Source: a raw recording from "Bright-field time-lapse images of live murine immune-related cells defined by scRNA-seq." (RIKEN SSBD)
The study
The depositors filmed single live mouse cells in bright field, isolated each with an automated cell picker and profiled it by single-cell RNA sequencing, which gave its type. One set covers three cell lines (T cell, leukemia, hematopoietic progenitor); another covers primary blood CD4+ T, CD8+ T and B cells.

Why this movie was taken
It is one of many recordings in a collection linking the appearance of live cells to a sequencing-defined type, and was not chosen for any event. This cell was assigned to the leukemia line; the lines were imaged as a mixture (inferred from the file name). Greyscale transmitted light, one focal plane, 20x objective, no fluorescent marker: brightness is optical contrast and depends on focus. 30 frames, 1 min apart, 0 to 29 min. The crop is 32 x 32 µm, enlarged 4x to 0.08 µm per pixel, so fine detail is limited. It appears to be re-centred on the cell in each frame (inferred), so travel across the dish cannot be read. Any other cell in view is of unknown type. No treatment or control is recorded; medium, temperature and substrate are unknown.

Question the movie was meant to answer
What do the shape, outline and internal texture of this cell look like over 29 minutes, and do they change?

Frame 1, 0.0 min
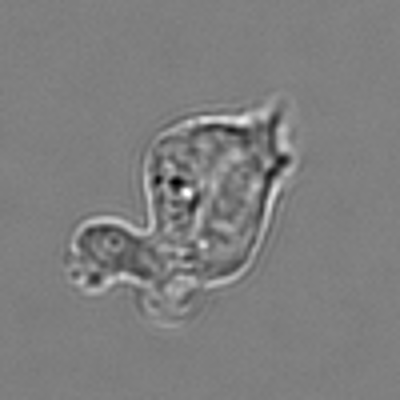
This is a single mouse leukemia-line cell, a blood-lineage cell whose shape is set by a thin cortex of actin and myosin beneath the plasma membrane. In such cells, actin polymerisation pushes out ruffles and lobes. Myosin contraction raises internal pressure, which can drive cytoplasm into rounded blebs where the cortex is weak or detached. The recording asks how stable this outline and interior are over 29 minutes in an apparently unperturbed cell, alongside its sequencing-defined identity.

At the start the cell is far from a resting sphere. Its main body, roughly 11 by 14 µm, extends a thick, smooth lobe about 6 µm long through a broad neck, and a smaller rounded bulge beside the neck lies partly out of focus. The opposite end is drawn into angular folds and points, suggesting a thin ruffle or an adhesion under tension. The cell therefore looks mechanically active and possibly polarised, but one frame cannot tell which end leads, or whether the lobe is growing or retracting. A second, attached cell is less likely for the lobe, since no boundary crosses the neck.

The large oval area on the ruffled side of the body is probably the nucleus. The strongly refractile granules next to it may be lysosomes, lipid droplets or other vesicles; contrast alone cannot identify them.

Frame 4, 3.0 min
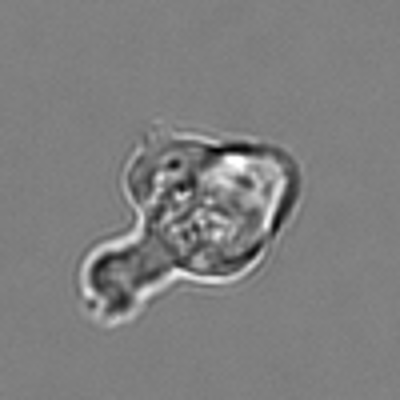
The cell is rebuilding its surface within single minutes while moving with its one persistent lobe at the rear. Measured against the faint, steady background texture, body and lobe both advance about 8 µm in 3 min toward the side away from the lobe. The side bulge beside the neck is gone by 1 min, a lifetime that would fit a retracted bleb, though it may simply have moved out of focus. The angular folds at the far end flatten as the body rounds up by 2 min, leaving a small ragged tuft on one flank. By 3 min a smooth, granule-poor shoulder bulges above the neck and a broad cap with a strongly refracting edge has formed at the leading pole. Actin-driven ruffling and pressure-driven blebbing are both plausible causes.

The lobe keeps its knobbed tip and largely granule-free interior while swinging about its base. A stable knob trailing a changing front resembles a leukocyte uropod, the contractile rear. A thin line now crosses the neck, weakening my earlier argument against an attached cell or fragment; it could equally be cortex left at the lobe's base.

The granules rearrange, and the nucleus can no longer be outlined confidently, partly because focus shifts as the body deforms.

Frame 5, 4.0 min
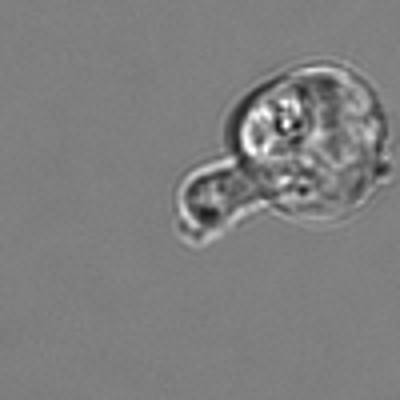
The cell gathers its body into a near-sphere about 12 µm across while still advancing, lobe behind. Relative to the dish, body and lobe both move about 5 µm in this minute toward the side away from the lobe, as a cell with a trailing uropod would; passive drift of the whole cell is the alternative. The leading edge keeps moving forward and passes the place where the broad cap stood, so the cap was overtaken and absorbed into the body more than pulled back. The smooth shoulder above the neck is left behind and gone, probably drawn in by cortical tension, as actomyosin reassembling under a bleb can do, though withdrawal of an actin-rich protrusion would look similar.

The lobe shortens only slightly and keeps its irregular tip and the dark spot inside it, so it is a more stable structure than the rest of the outline. A faint boundary still marks its base, so an attached fragment is not excluded.

The granules now form separate groups beside the neck and in the upper body. They may have been carried by cytoplasmic flow, or the body may have rolled, showing a different focal slice.

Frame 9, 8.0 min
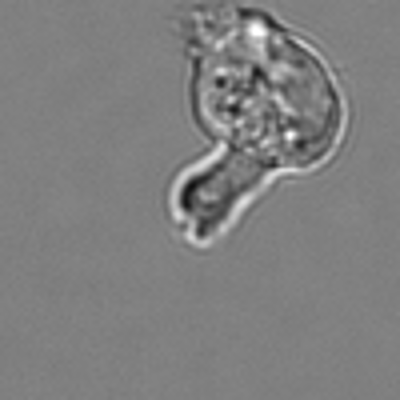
The cell is crawling or being carried steadily with its lobe behind, while repeatedly throwing out ruffles and fingers from the leading side. Relative to the dish it advances about 17 µm in these 4 min, and the lobe travels as far as the body, so it looks polarised and the rounding at 4 min was only momentary. By 5 min the far pole is pulled into a folded point. By 6 min folds and short spikes project from the upper body, and by 8 min a frilly patch sits on its flank while the rest has smoothed. Such thin, folded projections favour actin polymerisation over blebbing, though a smooth shoulder returned briefly beside the neck at 5 min and may be a bleb.

The lobe keeps its length and notched tip and swings by about 40° between 6 and 7 min, moving almost 9 µm. It is therefore not tethered to the dish, and behaves like a dragged or retracting uropod. From 6 min the granules gather between the neck and a smoother area, probably the nucleus, an order typical of polarised leukocytes. The lobe's outline runs continuously into the body and the line across the neck is no longer distinct, making an attached fragment less likely than I suggested.

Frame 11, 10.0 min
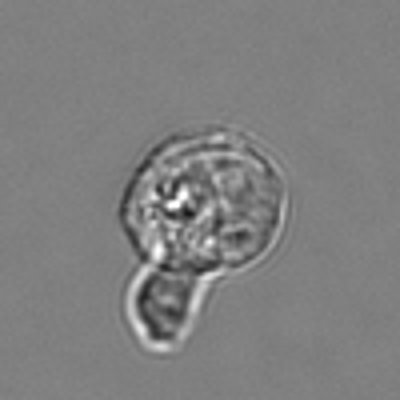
The cell has withdrawn or flattened its ruffles and rounded up a second time, so it appears to alternate between protruding and rounding. The frilly patch subsides by 9 min into a low, finely textured margin along the pole away from the lobe. By 10 min that pole is a smooth crescent about 1 µm deep, bounded inside by a second arc. The crescent could be a ruffle folded back onto the body, or a shallow bleb with the old cortex still beneath it; a focus shift over a curved edge could also double the contour.

The lobe shortens from about 8 to 6 µm and its notched tip becomes blunt, so it is remodelling too, perhaps by cortical contraction. A dark boundary again crosses its base, so I was too quick at 8 min to downplay an attached cell or fragment.

The granules now cluster beside the smoother, probably nuclear, area, while some remain near the neck; the body may have turned.

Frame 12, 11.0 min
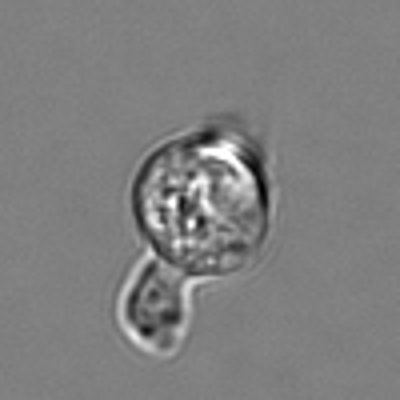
The cell tightens further into a sphere while gathering its remaining protrusion into one thick patch. The body narrows from about 13 to 11 µm without lengthening. Such a quick loss of projected area is more likely to mean that the body has become taller or turned than that it has lost volume; cortical contraction or weaker spreading could do this.

The shallow crescent at the pole away from the lobe is replaced by a strongly refracting cap on one flank, with blurred material just outside it. This favours a ruffle folded up out of the focal plane over a smooth bleb, though a tilted, thick edge could look similar.

The lobe re-extends slightly, bends, and its blunt tip rounds out, with several dark spots inside, so the shortening at 10 min was reversible. The body's contour still crosses its base, which could mean overlap at different heights or a true boundary. The granules spread out beside the smoother, probably nuclear, area.

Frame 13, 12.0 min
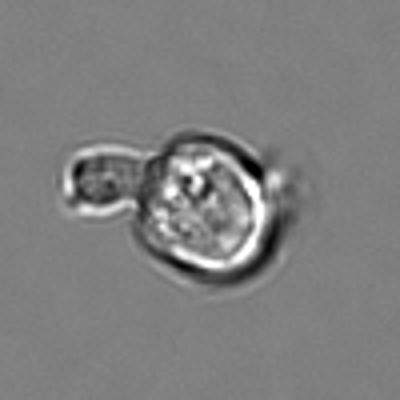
The cell changes course by swinging its body around its lobe within this minute. Relative to the dish the body sweeps about 12 µm while the middle of the lobe shifts only about 2 µm, and the lobe-to-body axis turns by about 80°. The out-of-focus ruffle-like patch stays roughly opposite the lobe and the smooth, probably nuclear, area shifts in the same sense, so the front-rear organisation is kept through the turn. The lobe, or a contact under it, acted as the pivot for this minute. A rounded body that has lost its own adhesion could be swung by rolling or medium flow about such a contact; active turning by a new front is less likely without a visible protrusion, although one-minute sampling could miss it.

The lobe shortens to about 6 µm again and squares off at its tip. A dark collar has formed at its base, probably a constricted cortex or overlapping membrane, so an attached cell or fragment remains possible.

A refracting rim now spans much of the body away from the lobe. This could be a broadened cap, but a rounder, raised edge would look similar; a raised body would also fit loose attachment.

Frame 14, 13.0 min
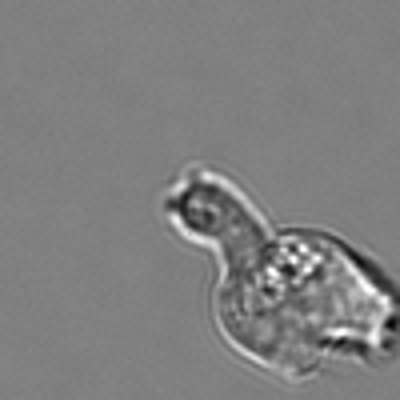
The cell has left its rounded state and sets off in a new direction, stretched along the lobe-to-front axis, which strengthens the case for a polarised cell with a uropod-like rear. Relative to the dish, body and lobe both move about 8 µm, body first. The lobe that served as pivot a minute ago is therefore released and carried along; this fits amoeboid crawling with rear detachment, though passive transport is not excluded. The body lengthens from about 11 to at least 14 µm, its far pole running out of view. That pole is drawn into angular, refractile folds, probably actin-driven ruffles. The thick refracting rim thins over the near side, suggesting a flatter body there.

The lobe re-extends to about 8 µm, its tip becomes notched again, and the axis swings a further 30° or so.

The dark collar has gone and lobe cytoplasm runs into the body without a visible boundary. The collar was therefore probably a transient constriction or overlap, and an attached cell or fragment is now less likely. Granules pack into a tight cluster at one side of the neck, as rear organelles often do in polarised leukocytes.

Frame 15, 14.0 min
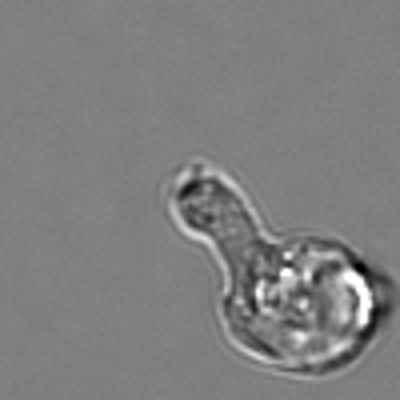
The cell rounds up for at least the third time by bringing its rear forward, while its front shows no retreat. Relative to the dish, lobe and body both advance about 6 µm in this minute, and the visible leading edge lies about 3 µm ahead of where the folded pole left view at 13 min. The body shortens from at least 14 µm to about 12 µm, and the angular folds give way to a curved, strongly refracting edge with only a small blurred remnant outside it. Because the pole at 13 min was cut off, some withdrawal beyond the view remains possible, but contraction that draws the rear up into a held front is enough to explain the shape. The remnant is probably a ruffle above or below focus.

The lobe stays at least 8 µm long while its notched tip rounds out. Its cytoplasm still runs into the body, again favouring one cell. An inner contour beside this continuous strip suggests a taller, rounded body over a flatter margin, though focus could double the edge.

The granules loosen toward the body's centre, and a smoother area, possibly the nucleus, lies beyond them, keeping the lobe–granules–nucleus order.

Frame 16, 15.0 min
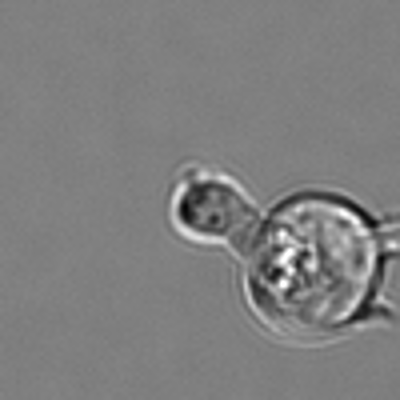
The cell rounds its body further while extending or exposing at least two separate processes on the side away from the lobe, so rounding and protrusion can happen together rather than strictly alternating, as I suggested at 10 min. The body tightens from about 12 to 11 µm, and the thick refracting cap is replaced by a more even, thin rim, as expected if cortical tension makes the body more spherical. The two processes leave from opposite ends of the former cap and run out of view. They could be new actin-rich protrusions, retraction fibres left by a recoiling body, or contacts with an unseen neighbour; their cut-off ends prevent a choice.

The lobe is drawn in toward the body: relative to the dish it moves about 5 µm, the body only about 2.5 µm, and the lobe shortens to roughly 7 µm. Rear contraction catching up with a slowing body would do this, as in uropod retraction. The body contour again partly crosses the base, probably overlap, given the continuity at 13–14 min.

The granules pack toward the neck, with the smoother, possibly nuclear, area beyond, preserving the polarised order.

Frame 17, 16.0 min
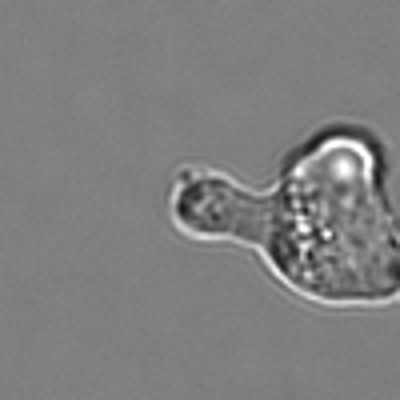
The cell nearly stops advancing and spreads out of its third rounded state. Relative to the dish the visible cell moves less than about 1 µm as a whole, while the lobe slides about 3 µm sideways and the lobe-to-body axis turns by 20°. The near-circular, 11 µm body becomes a broad sheet about 13 µm across that runs out of view on the side where the two processes left at 15 min. Those processes were therefore more likely advancing protrusions than retraction fibres, though a neighbour beyond the crop is still possible. Actin polymerisation probably drives the spread. The finely textured margin looks flatter, while a smooth, strongly refracting hump on one flank looks thick, perhaps a pressure-driven bulge or an upturned ruffle.

The lobe keeps its small tip spot as it shifts. Smooth membrane now runs from lobe to body with no contour across the neck, so the line at 15 min was probably overlap and this is one cell. The granules fan into a band beside the neck, keeping the rear-sided order; the nucleus cannot be outlined.

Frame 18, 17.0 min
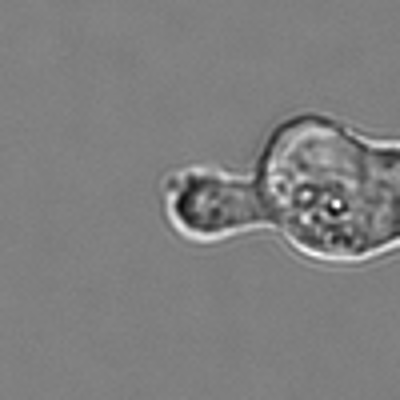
The cell narrows its broad sheet and resumes its advance along the lobe-to-front axis. Relative to the dish the body moves about 5 µm and the lobe about 6 µm, lobe behind. The body shrinks from about 14 to 11.5 µm across that axis, while a finely textured process roughly 8 µm wide runs away from the lobe and out of view. Actin polymerisation at the unseen front with cortical contraction at the flanks would produce this shape. A neighbour pressed against the body is also possible, because a faint line crosses the junction.

The smooth hump of 16 min has become a rounded dome, nearer the lobe, with an inner arc around smooth cytoplasm. It is therefore more likely a thick part of the body, possibly holding the nucleus, than the upturned ruffle I suggested. Its edge overhangs part of the neck, consistent with overlap.

The granules leave their band beside the neck and gather alongside the dome, so the lobe–granules–nucleus order is looser than I implied; flow or rolling could shift them. The lobe keeps pace with the body, as a retracting rear should.

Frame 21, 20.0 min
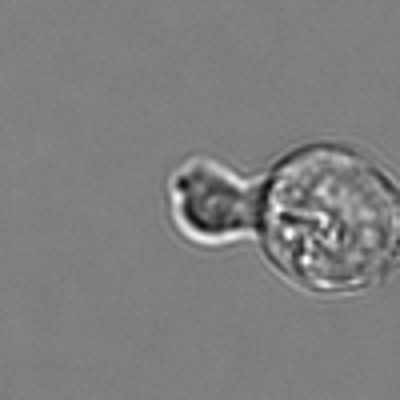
The cell rounds up for at least the fourth time while advancing about 14 µm in 3 min, lobe trailing, so rounding does not mean stopping. At 18 min the broad process merges into the body without the line that crossed it at 17 min, making the neighbour I considered then less likely. The body has moved into the space the process occupied, and the visible front never falls back, although it is cut off. Cytoplasm flowing into the process as the rear contracts therefore explains the merger at least as well as withdrawal. The body closes into a near-circle about 11 to 12 µm across by 19 min. Strongly refracting edges at the far side gather into one flank patch with blurred material outside, then largely fade by 20 min; they are probably membrane folded up as the body rounds and later smoothed or turned out of focus.

The lobe travels as far as the body. From 19 to 20 min it moves nearly 8 µm and swings to one side while the body goes almost straight ahead. The lobe thickens, and a dark collar returns at its base, probably overlap or constriction. Granules collect on the neck side beside a short rod-like feature, perhaps aligned vesicles or a membrane fold.

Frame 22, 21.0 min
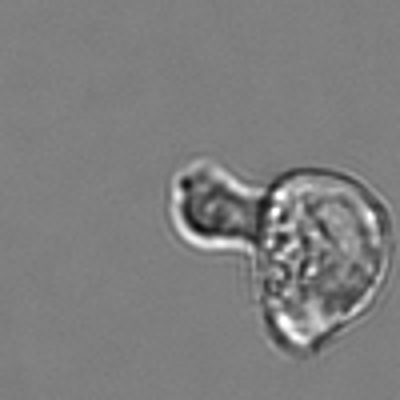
The cell breaks its rounded state again, but this time it extends sideways, roughly at right angles to the lobe. The near-circular body lengthens from about 11 to nearly 15 µm and narrows slightly, ending in a blunt point with a thick, refractile edge. The angular tip favours an actin-driven protrusion or a flank held at an adhesion over a rounded bleb, although its largely granule-free interior would suit either. Protrusion is therefore not confined to the pole opposite the lobe, so the front is less fixed than I suggested at 12 min.

Relative to the dish, body and lobe each advance about 3 µm, and the body veers toward the side of the new point, as expected if a lateral protrusion begins to steer it. The dark collar persists, so overlap or constriction at the neck remains open.

The granules spread into a band along the lobe side, and a smoother oval, probably the nucleus, appears beyond them, restoring the lobe–granules–nucleus order. The rod-like feature is no longer recognisable, so it was probably a transient alignment or fold, or left focus as the body turned.

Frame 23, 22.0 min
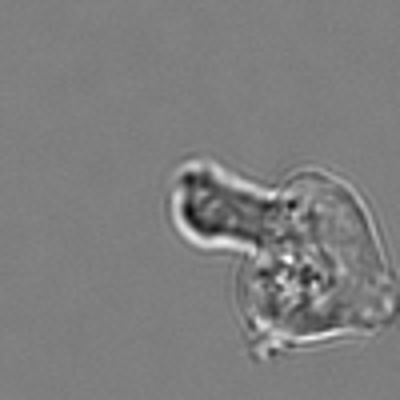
The cell spreads and flattens from its elongated shape as it advances about 3 µm, pulling its body into an angular form with two corners. The body's thick, dark contour gives way to a thin rim and more even interior, as expected if it has become shallower, although a focus change could contribute. A small knotted fold now marks the corner on the lobe's side, within about 1 µm of where the blunt point touched the dish a minute earlier. The cell has moved on while this spot stayed put, so it is probably an adhesion holding back the flank. A textured corner lies about 10 µm away, and the nearly straight edge between them suggests cortical tension strung between two adhesions or protrusions. A thin margin bulges below the neck, perhaps a lamella or shallow bleb.

The lobe moves with the body and keeps its thick refractile rim, so it probably stays tall. The dark collar disappears and granules reach the neck. Collars have tended to accompany rounding and fade with spreading, which favours a tall body overlapping the neck over a fixed boundary.

Most granules gather below the neck beside a smoother area, but the nucleus can no longer be outlined.

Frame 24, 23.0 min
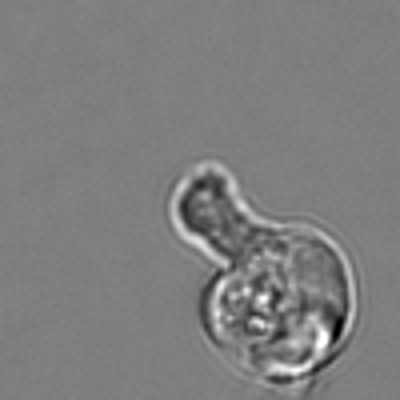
The cell rounds up again, at least the fifth time, so the angular spread of 22 min lasted about a minute. Both corners and the straight edge are gone, and the body is a near-circle about 12 to 13 µm across with a thicker refractile rim, as expected if cortical contraction or lost adhesion makes it taller. The knotted fold has left no trace at its place on the dish, so that flank was probably released. A strongly refracting curved fold now lies inside the pole away from the lobe, close to where the textured corner had been, with a faint wisp just beyond it. The body therefore seems to have moved up to that corner and folded its ruffle back; the wisp may be a retraction fibre or out-of-focus remnant.

Relative to the dish the lobe advances about 5 µm and the body nearly 4 µm, and the axis swings roughly 25°, so release of the flank came with the rear being drawn forward. The lobe's outline and granular cytoplasm run into the body with no collar despite the rounding, so collars follow rounding less closely than I proposed at 22 min.

Granules cluster on the neck side, with a smoother area beyond, probably the nucleus.

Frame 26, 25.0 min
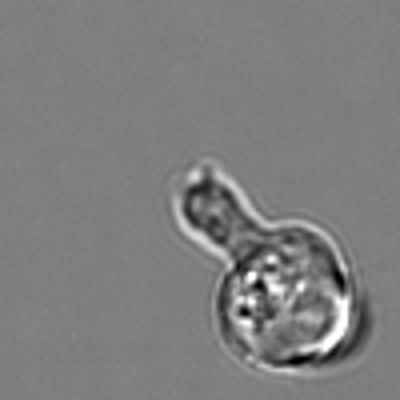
The cell makes its fastest straight advance so far and then rounds up within two minutes. Relative to the dish, body and lobe both move about 9 µm by 24 min and a further 2 to 3 µm by 25 min. At 24 min the body has flattened, with a thinner rim and granules scattered almost across it, and a tapering process about 6 µm wide runs out of view from the pole away from the lobe. The process leaves from the same part of the margin as the wisp seen at 23 min, so that wisp may have been an early protrusion instead of the retraction remnant I favoured. By 25 min the process is gone and the body is a sphere about 11 µm across. Its front lies slightly ahead of where the process left view, so the body may have filled the process as much as retracted it.

A strongly refracting arc with blurred material outside it now caps the same pole. It repeatedly accompanies rounding, supporting membrane folded up as the cortex contracts, though a tall edge also refracts.

The lobe follows the body and grows a small knob. Granules regather on the neck side, with a smoother, probably nuclear, area beyond: the rear-sided order returns on rounding. A curved thread among the granules at 24 min is probably a membrane fold or aligned vesicles.

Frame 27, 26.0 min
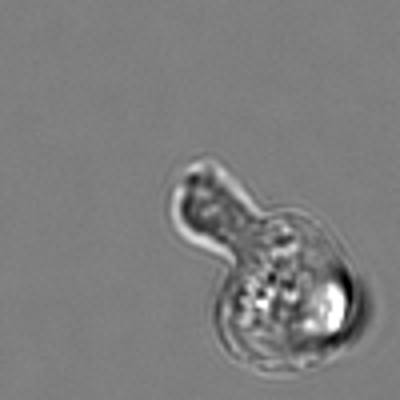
The cell starts to spread again from its rounded state, this time as a low skirt around much of the body instead of one process, while advancing about 4 µm with the lobe behind. The body widens from about 11 µm to roughly 12 by 13.5 µm, and its thick rim thins to a faint double contour on the shoulder beside the neck and along the opposite flank. Actin-driven lamellar spreading around a taller centre would produce this; shallow blebbing, with old cortex as the inner line, could look similar.

The refracting arc at the pole away from the lobe contracts into a compact patch about 3 µm across, now lying inside the outline. The arc may therefore have been partly the edge of a thick dome bending light, and not only the folded membrane I favoured at 25 min.

The lobe keeps pace with the body but loses its small knob, a minute-scale protrusion. The neck boundary fades as granules spread from the shoulder across the neck side; the nucleus can no longer be outlined.

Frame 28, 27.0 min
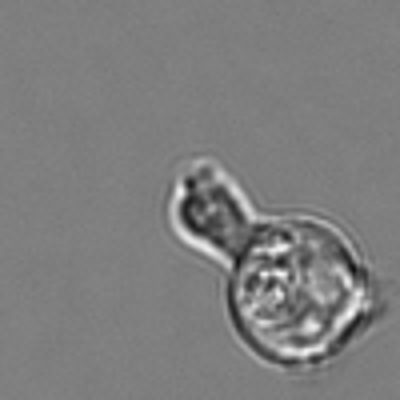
The cell withdraws the low skirt within a minute and rounds up once more, so the spreading that began at 26 min did not develop into a process. It still advances about 3 µm, front and rear together, so the skirt is lost mainly from the flanks. The body shrinks from roughly 12 by 13.5 µm to a near-circle about 11 to 12 µm across. The faint double contour gives way to a single, thicker rim, as expected if cortical contraction or lost adhesion makes the body taller. This reversal fits either a lamella pulled in or a shallow bleb recovered by new cortex.

The compact refracting patch at the pole away from the lobe disappears, leaving a blurred tuft just outside the rim. The patch may have been folded membrane that smoothed out or left focus. The tuft could be a ruffle remnant or a new protrusion, as at 23 min.

The lobe follows and narrows into a small knob at its tip again, while a partial boundary returns at the neck. Granules regather on the neck side, with a smoother, probably nuclear, area beyond, so the rear-sided order again returns on rounding.

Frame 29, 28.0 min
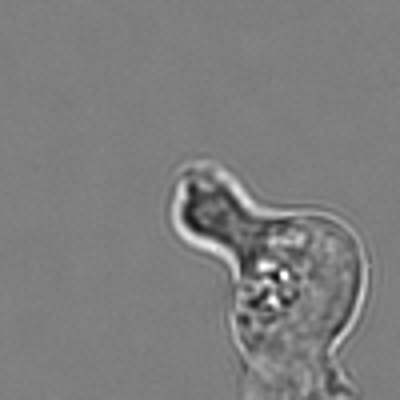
The cell breaks its rounded state again, sending a broad process out of view within a minute. The process is about 7 µm wide, finely textured and almost free of large granules. Its weak edge contrast suggests a thin lamella driven by actin polymerisation, with a small fold along one flank. The visible front gains at least 5 µm while lobe and body centre advance only about 2 µm, so this minute is spent extending the front more than bringing up the rear. The body opens into the process without a boundary, and its thick, dark rim thins to a smooth line, as expected if the cell flattens as material moves into it; a focus change could add to this.

The process leaves roughly 50° off the lobe axis, while the site of the tuft at 27 min is now smooth. The tuft was therefore more likely a ruffle remnant than the start of this process, unless the body turned.

The neck widens without a boundary, supporting one cell. The granules draw into a compact cluster on the neck side. The rear-sided order thus persists during spreading here, although the nucleus cannot be outlined.

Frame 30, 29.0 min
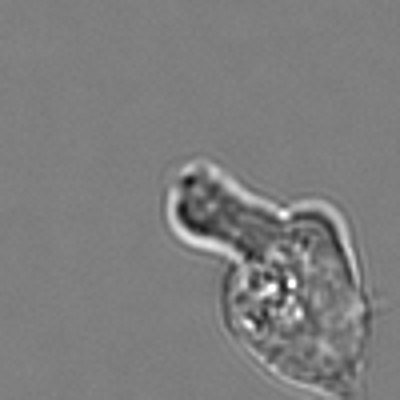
The cell replaces its broad process with a tapered body whose far end narrows to a corner at the edge of view, while body and lobe advance another 2 to 3 µm. The waist at the base of the process is gone, and both flanks now run smoothly to the corner. Either the body flowed into the process or the process was drawn back into the body; the continued advance suits flow, but the cut-off end leaves this open. A faint thread on the far flank may be a retraction fibre, favouring some withdrawal.

A sharp crease forms on one side of the neck, making the lobe look longer there. The shoulder beside the crease regains a thick rim, so it is probably taller again. Granules spread along the neck side, with a smoother, possibly nuclear, area beyond.

Over 29 minutes the cell has travelled about 90 µm from its start along a bent path of about 120 µm, mostly with the lobe trailing. It repeatedly protrudes and rounds within minutes, yet keeps one remodelling lobe and a loose rear-sided granule order. This is the behaviour of a polarised, amoeboid leukocyte with a uropod, although transport by the medium could have added to its movement.

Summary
This leukemia-line cell moves about 90 µm across the dish in 29 min with one lobe trailing, and remodels its outline almost every minute as it goes. The crop hides this travel, because it is centred on the body at 0–3 and 9–12 min and on the lobe at 4–8 and 13–29 min. Measured against the faint, steady background texture, the body follows a path of about 120 µm, on average 4 µm/min. Almost all steps run close to the lobe-to-body axis, body first. The main exception is at 12 min, when the body swings about 12 µm around a nearly stationary lobe and the axis turns by about 80°; the cell then sets off in a new direction.

Outward pushing, probably by actin polymerisation and sometimes pressure, alternates or overlaps with cortical contraction, probably by actomyosin. The cell forms folds and spikes at 5–8 min, extends or spreads at 13, 16–17, 21–22, 24, 26 and 28–29 min, and rounds at 4, 10–11, 14–15, 19–20, 23, 25 and 27 min. It keeps advancing, usually 2–7 µm/min, through the rounding steps. Several protrusions are therefore overtaken by the body, not clearly withdrawn.

The lobe, about 6–10 µm long, travels as far as the body and is not fixed to the dish, except perhaps as a brief pivot at 12 min. Its cytoplasm often joins the body without a boundary, so it is probably part of this cell. Granules mostly gather on its side. In migrating T cells the uropod trails, the microtubule-organising centre lies behind the nucleus (PMC2808253) and endo-lysosomes accumulate at the uropod (PMC13503823).

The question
Largely answered. The outline clearly changes, often within a minute: it is angular and lobed at 0 min, nearly round at 11 and 23 min, broad at 16 min and tapered at 29 min. The lobe and its contrast with the body endure throughout. Texture changes too: refractile granules scatter and regroup, the rim thickens or thins, and folds or caps appear, although focus contributes. The nucleus is only intermittently suggested as a smoother area.

The cell or its processes touch or leave the crop edge at 5–6, 8, 13–24 and 28–29 min, so full outline, front position and area are uncertain there. Single-plane images cannot give height or volume. One cell cannot define the line's appearance: in other recordings of this line, one cell stayed round and stationary, while two were elongated and travelled about 100 µm.

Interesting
1. Travel with a trailing lobe. The lobe is probably a uropod; I am confident that it persists and trails, and fairly confident of its identity. Whether the cell propels itself is less certain. Movement along its own axis and front ruffles favour crawling, but two other lobed leukemia cells moved in a similar direction, and a round progenitor cell with the same plate number drifted steadily about 10 µm/min. A T cell with that plate number moved only about 16 µm, against a simple shared drift, but whether these were filmed together is not recorded. Film a wide field with inert beads to measure flow, and image CD44 or phosphorylated ERM proteins with myosin.

2. Rounding without stopping. Several later cycles last about 2–4 min. They could be a crawling cycle in which a front extends and the contracting rear catches up, set by alternating Rac and Rho activity or unstable adhesion. The shape changes and advance are clear, but the mechanism is speculative and one-minute sampling may miss cycles. Film every few seconds with actin and myosin reporters, inhibit ROCK or Arp2/3, and vary adhesion. Volume imaging would separate rounding from turning.

3. Granules mostly on the lobe side. They may be lysosomes or other vesicles held near a rear centrosome, or displaced by the nucleus. I am moderately confident of the bias, but it loosens at 17 and 24 min. Label DNA, lysosomes, lipid droplets and centrosome, then depolymerise microtubules.

